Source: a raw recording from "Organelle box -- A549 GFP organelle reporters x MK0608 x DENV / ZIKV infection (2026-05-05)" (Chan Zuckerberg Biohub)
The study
Live A549 human lung adenocarcinoma cells carry one GFP organelle marker and one mCherry virus reporter. They are imaged with or without dengue or Zika virus, in MK-0608 (an inhibitor of viral genome replication) or its solvent DMSO.

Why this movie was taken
It is one field from well E3, uninfected with 30 µM MK-0608. Companion movies show the same marker uninfected in DMSO (E2) and Zika-infected in DMSO (E4). Top left: GFP-SEC61B, endoplasmic reticulum. Top right: label-free phase, one plane. Bottom left: mCherry pAL17, a Zika translocation sensor; from general knowledge, such sensors are anchored in the endoplasmic reticulum and enter the nucleus once cut by viral protease. Bottom right: merge, GFP green, mCherry magenta. Spinning-disk confocal, 0.353 µm per pixel. Four frames, at 0, 6, 12 and 18 h after the first, so events between frames are missed. GFP is a maximum projection that may not span the full cell depth; display uses gamma 0.7 and the brightest parts can saturate. Bleaching, drift and focus are uncorrected. The field was not chosen for its content.

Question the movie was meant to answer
In uninfected cells given the drug, what do the endoplasmic reticulum marker, the sensor and the cells look like over 18 h, and does anything change?

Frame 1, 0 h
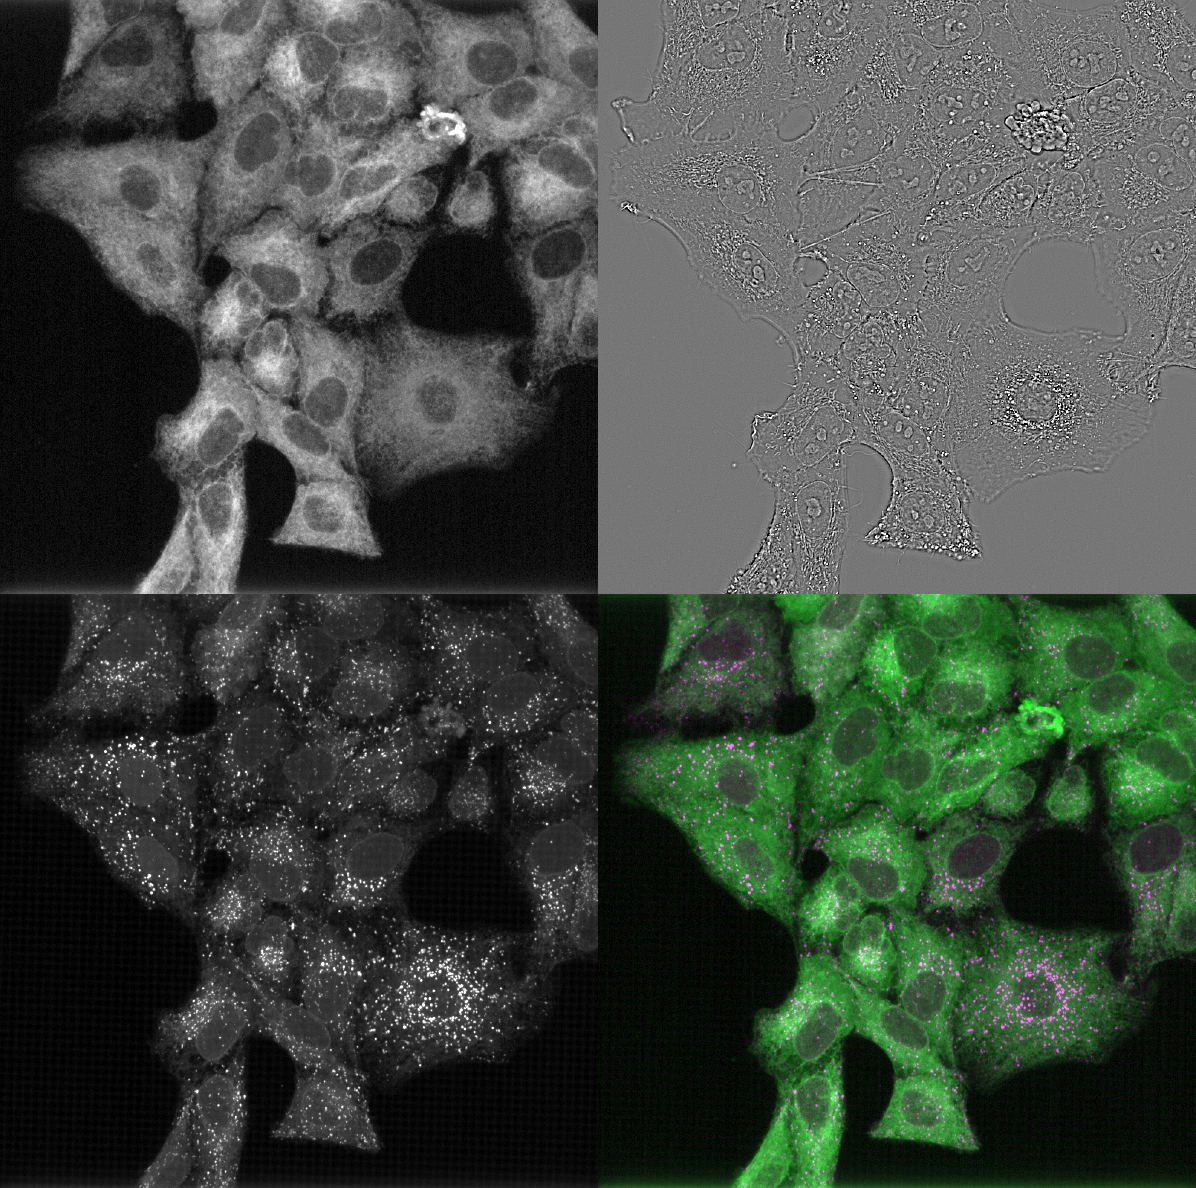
These A549 cells are epithelial cells from a lung adenocarcinoma, and their endoplasmic reticulum is marked by GFP-SEC61B, a subunit of the channel through which new proteins enter that organelle. Flaviviruses build their replication sites on this membrane, and their protease should release the ER-anchored sensor into the nucleus. MK-0608, a nucleoside analogue, blocks viral RNA synthesis; with no virus here, the well tests what drug-treated cells do on their own.

The cells form a spread, subconfluent sheet with open gaps, and phase shows intact nuclei with distinct nucleoli. The ER runs from the nuclear envelope, visible as a thin rim, out to the thin cell margins, denser beside some nuclei and varying in level between cells. Several SEC61B rims are already notched, lobed or partitioned, so irregular nuclei are part of the starting population. One shrunken, blebbed cell with intense SEC61B signal is probably dying.

The sensor is brightest in puncta, many around the nucleus, that do not follow the ER network. They are probably lysosomes, where mCherry keeps fluorescing, though aggregates are possible. Beneath them a dim diffuse signal outlines some nuclear envelopes and fills one upper cell strongly, so part of the sensor probably does sit in the ER. In the large flat cell, puncta share the perinuclear zone with phase-visible granules and some overlie the nucleus. Nuclei carry about as much diffuse sensor as nearby cytoplasm (0.8 to 1.5 times); without virus, this is a baseline, perhaps from leaky cleavage, incomplete anchoring or ER above and below the nucleus, against which translocation must be judged.

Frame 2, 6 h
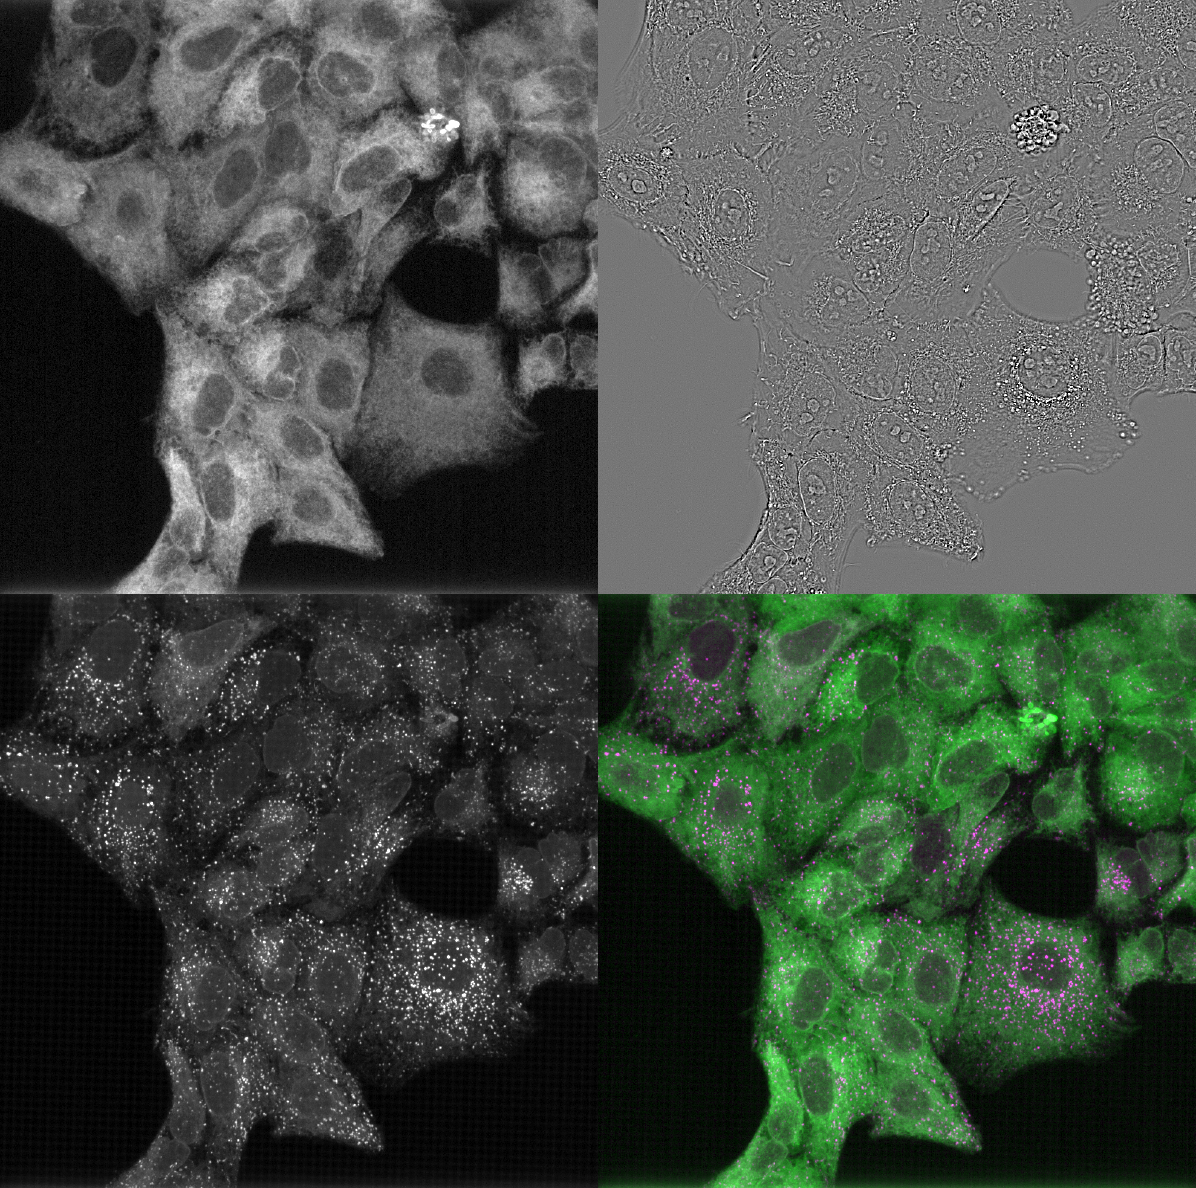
The cells are mainly moving and rearranging, so 6 h in MK-0608 has not stopped the spreading of a subconfluent epithelial sheet. Cells now cover about 72% of the field, up from 67%. Two small gaps on the left have closed, the left border has moved outward, the notch between the lower cells has largely filled, and the larger gap on the right has narrowed from about 1,400 to 900 µm². Small neighbouring cells with paired nuclei near the right gap could be recent daughters, but no mitosis was caught and they may have migrated in.

The ER still runs from nuclear rim to cell margin, with no obvious collapse or swelling. The blebbed cell has broken further into round bodies holding condensed SEC61B signal, which supports apoptosis. One cell of the pair bordering the right gap is studded with refractile round bodies that protrude past its free edge. They are probably surface blebs, which also accompany cytokinesis and cell spreading (PMC6391022); the lower cell that had a blebbed margin at 0 h is intact here, so they need not mean stress.

The sensor remains punctate, with nuclei at the same faint, diffuse level relative to cytoplasm as before, so there is no sign of translocation. In the large flat cell, puncta still ring and overlie the nucleus; as discrete spots they are probably vesicles above or below it.

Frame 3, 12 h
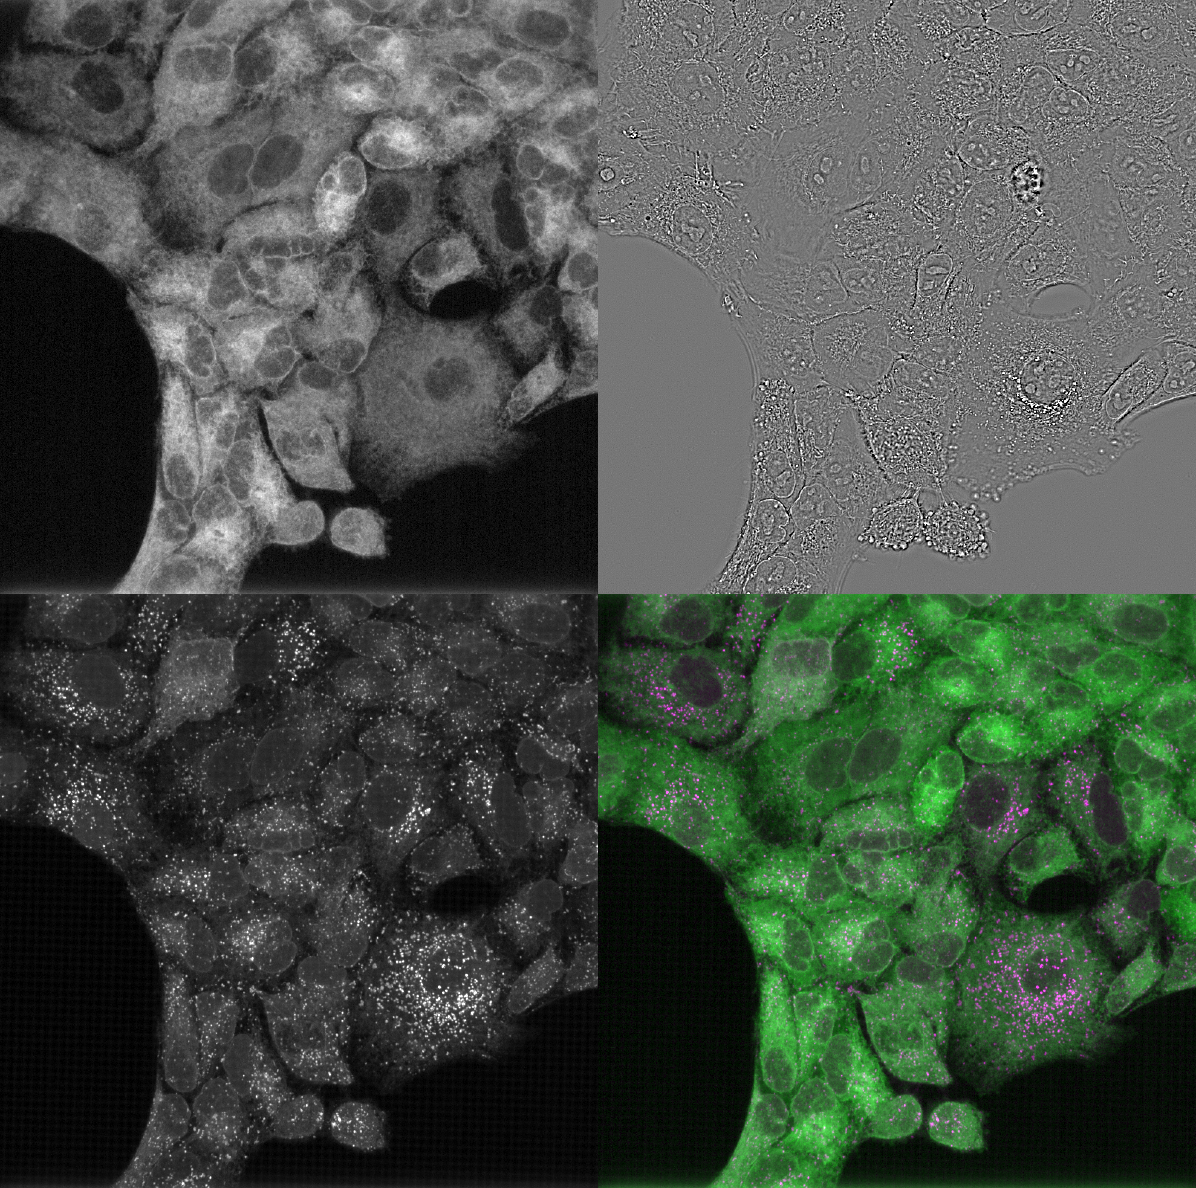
The sheet is becoming more crowded while it keeps spreading, to about 76% cover. More, smaller cells now pack the centre and lower strip, the left border has straightened into a smooth arc whose middle barely moved, perhaps held by a tensioned actin edge, and the right gap has shrunk to about 260 µm². Proliferation probably contributes alongside migration. Two rounded, blebbed cells now sit at the lower edge, close to where one spread cell lay, and may be its daughters, though detachment through stress would look similar.

SEC61B rims outline lobed or partitioned nuclei in several cells, one a row of small compartments. Lobed nuclei were already present at 0 and 6 h, so these extend an existing trait; faulty mitosis or incomplete nuclear re-formation could produce them, and nothing here ties them to MK-0608. The ER otherwise remains continuous. The apoptotic remnant persists in phase, smaller and shifted with the moving sheet, but has lost its intense SEC61B signal, probably through lysis or degradation. No second corpse has appeared beside the right gap, where the bleb-covered cell lay; ordinary flat cells occupy the place, which argues against death there.

The sensor remains punctate, densest around the large flat cell's nucleus. The upper cell with strong diffuse sensor, present since 0 h, shows it through the cytoplasm and along the nuclear rim, as expected for ER-anchored protein. Its nucleus is no brighter than its cytoplasm, so translocation is still absent.

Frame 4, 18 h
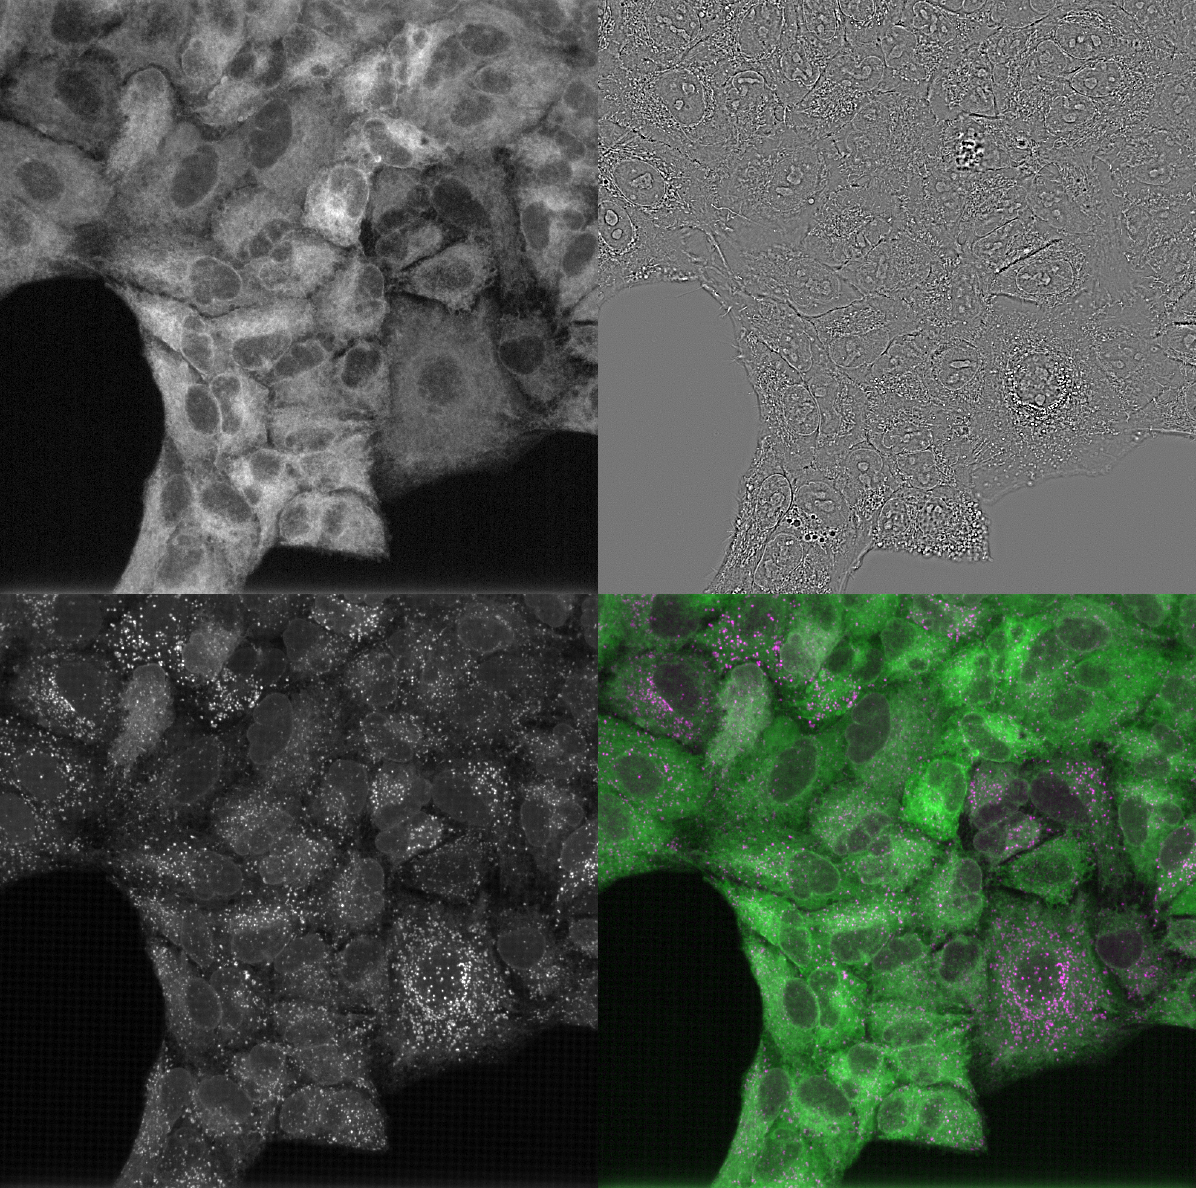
The sheet is still filling in, and new cells are probably being added by division. Cells cover about 80% of the field. The small right gap has closed into a tight cell-cell contact, and the left border has advanced further, mainly at its upper and lower ends. The two rounded cells at the lower edge appear to have flattened into a side-by-side pair, one still blebbed, which favours recent daughters over detaching, stressed cells. Two cells with diffuse cytoplasmic sensor now lie where one was, probably siblings that inherited its expression. Another field of this well holds rounded metaphase cells at this time, so 30 µM MK-0608 does not block entry into division.

The cluster of small nuclear compartments persists. Above the closed gap, in a SEC61B-dim, punctum-rich region, two small cells lie on either side of a straight contact, each with its own nucleus and cluster of puncta, beside a cell with one large smooth nucleus. They look like neighbours, possibly daughters, rather than one fragmented nucleus, although the upper nucleus is itself notched. The apoptotic remnant has moved again with the sheet and lies against a healthy cell, which may be clearing it.

The ER remains continuous. The sensor is still mainly punctate, ringing the large flat cell's nucleus, without nuclear accumulation: nuclei still roughly match nearby cytoplasm, and the brightest puncta are dimmer than at 0 h, probably from bleaching or dilution. Over 18 h the main change is growth and rearrangement.

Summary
These uninfected A549 cells behave as a growing epithelial sheet throughout 18 h in MK-0608, covering about 67% of the field at 0 h and 80% at 18 h. SEC61B marks a continuous ER, running from nuclear envelope to cell margin, at every time point. The sensor should stay tethered to that membrane until viral protease cuts it; here its brightest signal is in puncta, over a dim diffuse signal that outlines some nuclear envelopes and also lies in nuclei.

At 0 h the sheet has open gaps, some lobed nuclei and one shrunken, blebbed cell. By 6 h cells have closed two small gaps and that cell has fragmented, consistent with apoptosis. By 12 h smaller cells crowd the centre, some nuclei are strongly compartmented, and two rounded cells sit at the lower edge. By 18 h the last small internal gap has closed, a flattened pair lies where the rounded cells were, and the dead remnant has shrunk. Crowding suggests division alongside migration, but no mitosis was caught in this field, and cells may also have entered it.

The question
The movie largely answers this. All four frames show a continuous ER without obvious collapse or swelling, and a mainly punctate sensor without nuclear accumulation. Sampled nuclei hold about as much diffuse sensor as nearby cytoplasm (medians 1.06, 1.04, 1.00 and 0.93), as in the uninfected DMSO well; in the Zika well, translocated nuclei at 18 h exceed cytoplasm several-fold. In a related ER-anchored reporter, uninfected cells likewise showed no nuclear increase (PMC9640912). What changes is the sheet: it becomes denser and its gaps close. Two DMSO fields behave alike (71 to 87% and 64 to 87% cover), and two other fields of this well reach 90 and 95%, so no drug effect on spreading is apparent. Metaphase cells in another field of this well show that mitotic entry continues. Most cells survive, with one clear death. These few fields come from single wells, so a mild effect is not excluded. The brightest sensor puncta dim in both drug and DMSO wells, probably through bleaching or dilution, so the drug need not explain it.

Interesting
1. Several nuclei are lobed or divided into compartments outlined by SEC61B, conspicuous at 12 and 18 h but present from 0 h. Uninfected DMSO fields show the same shapes, also from their first frame, so they are probably ordinary instability of this cancer line rather than a drug effect. The shapes are fairly certain, the cause is not. Test: blinded counts in many fields per well, with a chromatin marker and frames every few minutes.

2. The sensor's puncta do not match the SEC61B network, and occur equally in DMSO. They probably hold mCherry in lysosomes, where it is known to keep fluorescing (PMC3931630), perhaps delivered by ER-phagy; moderate confidence. Test: lysosome dye, lysosomal protease inhibitors and autophagy-deficient cells.

3. The large flat cell stays undivided in every frame, keeping many puncta and phase-visible granules around its nucleus. It may be senescent or polyploid, storing undegraded material; low confidence, since slow cycling would look the same. Test: DNA content, EdU incorporation, senescence-associated β-galactosidase and longer tracking.

